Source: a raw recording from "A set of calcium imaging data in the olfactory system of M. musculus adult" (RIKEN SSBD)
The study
In vivo two-photon GCaMP imaging at several levels of the mouse olfactory system, comparing activity during nasal airflow and during odors at several dilutions.

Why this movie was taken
It is one trial of a concentration series that includes ethyl hexanoate, amyl acetate and blank trials, collected to compare odors and dilutions. A tracheotomized living mouse gets artificial sniffing, one cycle per 0.6 s (inferred). Odor: ethyl hexanoate 1:300 (inferred from the file label). Imaged are olfactory bulb mitral/tufted cells, inferred to be dendrites in glomeruli, with GCaMP3 (brighter when calcium rises). Both panels show the same 473 x 24 µm strip. Top: gray fluorescence, lightly smoothed. Bottom: dF/F against the mean of 48-53 s, 4 µm blur: black no change, red +30%, yellow +80%, white +150% or more, blue -25%, cyan -50%. 202 frames, 0.109 s apart, each the mean of 3 scans, cover 48.0-69.8 s of a 73 s recording. Odor onset at about 55 s is only inferred from sampled trials of the series; offset is unknown. No breathing trace, motion or bleaching correction; detector offset not subtracted. Individual structures are not labelled.

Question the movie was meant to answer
Does fluorescence along the strip change around the odor period at this dilution, and if so where, when and in which direction?

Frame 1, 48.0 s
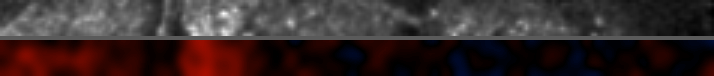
Mitral and tufted cells are the output neurons of the olfactory bulb. Each usually sends one apical dendrite into a single glomerulus, where it meets sensory axons that all carry the same odorant receptor [PMC4153298]. Odor reaching the nose drives glutamate release from those axons, the dendrites depolarize, and calcium enters and brightens GCaMP3. Periglomerular and short-axon cells inhibit the same circuit, so a glomerulus can be excited, suppressed or left unaffected. Airflow alone can also drive sensory neurons, at least partly because they are mechanically sensitive [PMC7378796], so artificial sniffing may pace activity before any odor arrives. The trial asks which parts of this strip respond to ethyl hexanoate at 1:300, and in which direction.

The tissue is now in its pre-odor state, but it is not uniformly quiet. Calcium is raised by about 15% in the brightly labelled, speckled neuropil beside a narrow dark gap and by about 8% in the neuropil across that gap, while the rest of the strip stays near baseline. These patches are probably separate glomeruli, with vessels or glomerular borders as the gaps. Their shared rise could be sniff-driven or spontaneous activity; a slow decline across the baseline window could also produce it, and one frame cannot decide.

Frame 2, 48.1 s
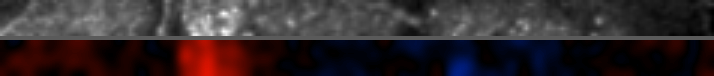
The two patches of mitral/tufted neuropil that began with raised calcium now part ways, most likely because they follow the sniff at different delays. The brightly labelled patch beside the gap edges up from about 15% to 19% above baseline, while the neuropil across the gap eases from 8% to 4%. In a blank trial of this strip every glomerular region swings by about 4-6% around its mean once per 0.60 s, and the bright patch peaks roughly 0.05 s after the neuropil across the gap and 0.1 s after the regions farther along. Receptor sensitivity to airflow, axon input strength and local inhibition could all set such a delay.

A drop of 4% in 0.11 s is within reach of GCaMP3, whose signal in beating heart cells decays in about 0.2 s [PMC4630588]. The small spot farther along that dips by up to 13% lies in a region that as a whole is only 3% low, so it is a brief local dip rather than evidence of inhibition. This is all before the inferred odor onset.

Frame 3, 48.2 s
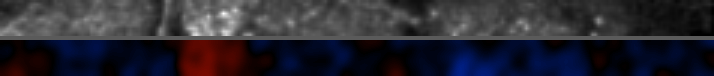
The mitral/tufted neuropil along the whole strip is now falling together, as expected in the trough that follows a sniff-driven calcium rise. The bright patch of mitral/tufted neuropil drops from about 19% to 10% above baseline yet remains the only sizeable region clearly raised. The neuropil across the gap slips to 2% below baseline and the region farther along to 5% below. The two patches no longer diverge: the bright one has simply turned down a fraction of a sniff later.

A drop shared by so many probable glomeruli fits a common airflow-paced input, since one 0.6 s cycle spans five to six frames and swings of this size also occur in a blank trial of this strip. A focus shift should move every region at the same instant, which the staggered fall does not. The broader dip farther along is part of this shared trough and gives no evidence of local inhibition. None of this is odor-related yet.

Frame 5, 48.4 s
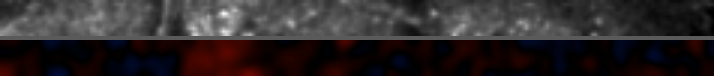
The mitral/tufted neuropil stops declining and begins to rise again, probably at the start of the next sniff. The bright patch dims further, to about 5% above baseline, while most of the strip sits 1-4% below it. Within the next 0.11 s the patch recovers to about 8%, the regions farther along rise to 1-2% above their means, and the neuropil across the gap climbs only from 4% below baseline back to its mean. The dip farther along is gone, which argues against lasting local inhibition there. That the neuropil across the gap trails the farther regions fits glomeruli following the same sniff at slightly different delays.

One trough and recovery cannot establish a rhythm by itself, but its size of about 10% from peak to trough matches the sniff-paced swing of this strip in a blank trial. What sets the bright patch apart is that it has stayed above its own later mean throughout, so it probably carries a slower elevation, either higher ongoing activity or gradual signal loss, beneath the shared rhythm.

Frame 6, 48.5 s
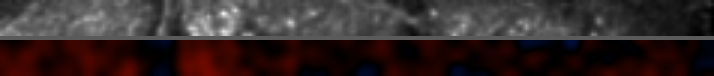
The mitral/tufted neuropil across the gap catches up, rising from its mean to about 6% above it within 0.11 s, so the lag I noted there was brief. The bright patch stays about 9% raised, while most of the strip beyond it remains near baseline. The rise is therefore strongest in one probable glomerular region at this instant, as expected if sensory axons there deliver a stronger or later airflow-driven input, or their target dendrites are less inhibited.

GCaMP3 can brighten this quickly when calcium enters. The region was also raised by 8% at 48.0 s, about 0.5 s earlier and close to one 0.6 s sniff cycle. That return makes sniff pacing more plausible, though two small peaks do not establish a rhythm. The same region pulses once per sniff in a blank trial, so no odor is needed to explain it. Sideways tissue movement is too small to produce it, at a few hundredths of a micron per cycle; movement in depth cannot be measured here.

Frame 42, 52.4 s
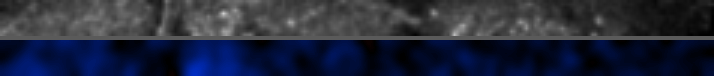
Airflow is pacing the mitral/tufted neuropil before odor: since 48.5 s nearly every probable glomerulus has brightened and dimmed once per 0.60 s, by roughly 8-9% from trough to peak. The blank trial shows the same rhythm, and the bright patch follows its neighbours by about 0.1 s, so this is probably repeated sensory drive at slightly different delays. A focus or brightness fluctuation would hit all regions at once.

Beneath that rhythm the bright patch has lost its early elevation. It averages about 6% below its baseline mean over the last sniff and reaches 11% below in this frame. This supports the slow component suspected at 48.4 s. It is not evidence of inhibition, because the reference averages 48-53 s, so a patch that starts high must later read low.

Uniform bleaching should lower every glomerulus by a similar fraction, yet the others changed by only a few percent. Fading early activity, perhaps through receptor adaptation or local inhibition, could explain that. The patch also wanders slowly in a blank trial, so its activity is unsteady without any odor, and this decline could mask or mimic a suppressive odor response.

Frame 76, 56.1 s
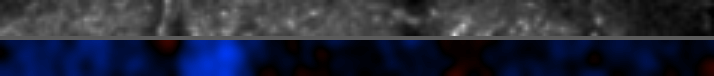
The bright patch of mitral/tufted neuropil has settled lower still, about 11-18% below its baseline mean, and it stays low through a whole sniff while the neuropil on both sides rises to 2-3% above baseline and then dips again. The deficit ends sharply at the dark gap and at the patch's far border, so it probably belongs to a single glomerulus. Bleaching or a focus shift affecting the whole strip equally would not pick out one patch, and sideways movement has stayed within about 0.1 µm.

This is about 1 s after the inferred odor onset, so inhibition by periglomerular or short-axon cells is possible. However, the patch was already falling before odor, and its further drop since 52.4 s is slower than that earlier decline. Fading sensory drive or adaptation is as good an explanation. The airflow rhythm still runs everywhere, including the neuropil beyond the second gap, and no glomerular region shows sustained excitation. In two lower dilutions of this odor, responses are already under way by 55.5 s, so here the odor has probably not yet taken effect.

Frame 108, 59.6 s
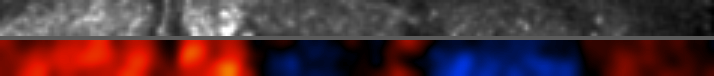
The mitral/tufted neuropil on both sides of the first gap is now clearly excited, consistent with ethyl hexanoate activating sensory axons there. The change began near 56.5-57 s. The bright patch jumped from 17% below baseline to about 5% above; the neuropil across the gap sagged to 6-9% below, then both climbed in steps, one pulse per sniff. By 59.4 s successive peaks had reached 47% in the patch and 37% across the gap, easing to about 30% and 25% by 59.6 s. Neither returns to baseline, probably because each inhalation adds calcium before GCaMP3's signal from the last has decayed. A narrow strip at the edge of the second gap and the far end also brighten, by about 10% and 6-9%.

The neuropil beyond the second gap shows the opposite response. From about 57 s it lies flat at 8-10% below its mean and stops following the sniff, a rhythm it had kept until then. It does the same at two lower dilutions of this odor but not in a blank trial, and sideways movement is under 0.1 µm, so this is probably real suppression of airflow-driven activity. Short-axon cells could carry it between glomeruli [PMC6565375], or the sensory input itself may fall, as dual imaging of glutamate and calcium elsewhere found [PMC8059884].

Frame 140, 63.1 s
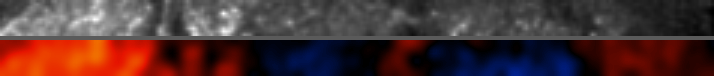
The two excited mitral/tufted regions beside the first gap now separate. The bright patch kept building sniff by sniff, from a peak of 47% at 60.6 s to 65% at 62.3 s, its strongest activity so far, while the neuropil across the gap pulsed steadily to about 42% each sniff. Then the patch missed a round of excitation: it fell by half in about 0.3 s and to 10% by 63.1 s, a decay plausible for GCaMP3. The neuropil across the gap instead dipped to 22%, climbed to 43% at 63.0 s and eased.

Beyond the second gap the neuropil stayed flat and 5-8% below its mean until 62.6 s, then sprang back to within 1% of baseline at 62.8 s, as if an airflow pulse had got through again, before dipping. The strip at the gap's edge is fading from its 17% plateau, and the far end, which peaked at 19% near 61.5 s, is down to about 10%. Excitation ending in one glomerulus just as suppression loosens in another suggests that odor drive itself dropped near 62.6 s. The neuropil across the gap may still respond because its receptor is more sensitive to the odor that remains; slower adaptation or less local inhibition could look similar.

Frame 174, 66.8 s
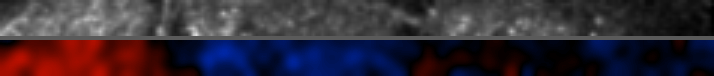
The ethyl hexanoate response is waning unevenly. The bright patch of mitral/tufted dendrites has lost its excitation, returning to baseline by about 64 s and then lying roughly 4-13% below it. That resembles its pre-response low, so it has probably returned to its drifted resting level, although inhibition after the response could contribute. The neuropil across the first gap remains active but weaker, still pulsing each sniff with peaks of 36% at 64.8 s, 32% at 66.0 s and 25% at 66.6 s. Its sensory axons probably still receive effective drive, as a more sensitive receptor would allow while odor clears; slower adaptation would look similar.

Beyond the second gap, the neuropil has not only lost its deficit but resumed its sniff rhythm, with peaks growing to about 9% above baseline by 66.6 s, slightly more than before odor. Returning sensory drive or release from inhibition could both do this, and a similar small overshoot follows the response at 1:900. Sideways drift totals only about 0.3 µm and is gradual, so it is an unlikely cause. The stretch between the gaps behaves differently: it stays 5-9% low and hardly follows the sniff at all. The far end has lost its elevation.

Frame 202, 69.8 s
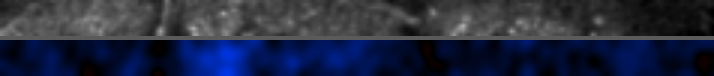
The mitral/tufted neuropil across the first gap has now also lost its ethyl hexanoate response, most likely because sensory drive has fallen away as odor cleared. Its pulses shrank from about 15% at 67.2 s to 2% at 68.4 s, and over the last sniff it swings only between 2% above and 5% below baseline. The neuropil beyond the second gap keeps its restored rhythm, peaking at 9% near 67.7 s and then at about 4%. Airflow pacing is enough to explain both of these late swings.

The stretch between the gaps is the exception. It stays 5-8% low and its sniff rhythm remains at about a quarter of its pre-odor size, whereas in a blank trial it persists to the end. Its airflow response has therefore not recovered; lasting inhibition or adapted sensory input could explain that.

The bright patch stays about 8-15% low, as before its response, which fits slow drift better than new inhibition, though it cannot exclude it.

The trial's clearest response is thus a reversible excitation of two neighbouring probable glomeruli, with the brighter one ending sooner, together with a reversible loss of airflow-paced activity beyond the second gap.

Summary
Mitral and tufted dendrites in each glomerulus receive glutamate from sensory axons sharing one odorant receptor, under local inhibition. Excitation raises calcium and brightens GCaMP3. Before odor took effect, most of the strip pulsed once per 0.60 s by roughly 8-9% from trough to peak, as it also does in a blank trial. Different regions peaked up to 0.14 s apart, which fits airflow driving each glomerulus at its own delay. Meanwhile the bright patch slid from about 15% above its mean to 17% below. Near 57 s the strip split. The bright patch and the neuropil across the first gap climbed sniff by sniff, to peaks of 65% at 62.3 s and about 42% from 60 to 63 s. The neuropil beyond the second gap fell 8-10% and stopped following the sniff. Near 62.6 s the bright patch's response collapsed and the rhythm beyond the second gap began to return. The neuropil across the first gap went on pulsing and reached baseline near 68 s, probably as odor cleared.

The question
Yes, in both directions. Calcium rises in the two probable glomeruli beside the first gap (about 57-63 s in the bright patch, 57.5-68 s in its neighbour), and by 10-20% at the second gap's edge and the far end. It falls beyond the second gap from about 57 to 62.6 s. The blank trial shows none of these sustained changes, apart from a smaller transient in the bright patch that peaks at 25%; the ethyl hexanoate trials at 1:900 and 1:2700 show them all. Those trials respond from about 55.3 s for a similar 5.6 s, so here the odor probably acted about 1.5 s later than the inferred onset. The bright patch's sniff-averaged peak falls with dilution (49, 34 and 24%), its neighbour's less evenly (33, 32 and 23%). With one trial each, this is a trend, not a measured concentration dependence.

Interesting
1. Odor abolishes the airflow rhythm beyond the second gap rather than just lowering its signal, and the rhythm returns within 1-2 s after about 62.6 s. Sideways movement is too small to explain it, and an amyl acetate trial at 1:8100 leaves the rhythm largely intact. I am fairly sure the suppression is real; the cause is open. Short-axon cells could inhibit across glomeruli [PMC6565375], but in other work suppressed mitral/tufted calcium usually came with reduced glutamate input [PMC8059884]. Image sensory-axon calcium or glutamate here, and silence short-axon cells.

2. The bright patch stops within a sniff or two of the suppression ending, so its end probably marks odor offset, and its neighbour outlasts the odor. The neighbour's response lingers about 4 s past the patch's here and 2 s at the two lower dilutions, as a sensitive receptor exposed to slowly clearing odor would. Slow adaptation or weak inhibition remain possible. Record odor concentration in the nose and extend the dilutions.

3. The stretch between the gaps loses its sniff rhythm during odor and has not regained it by 69.8 s, although the neuropil beyond the second gap has. In the blank the rhythm persists. The loss is clear, the cause a guess: lasting inhibition or adapted airflow input. Record for longer, vary the sniff rate, and image a calcium-insensitive label to rule out movement in depth.

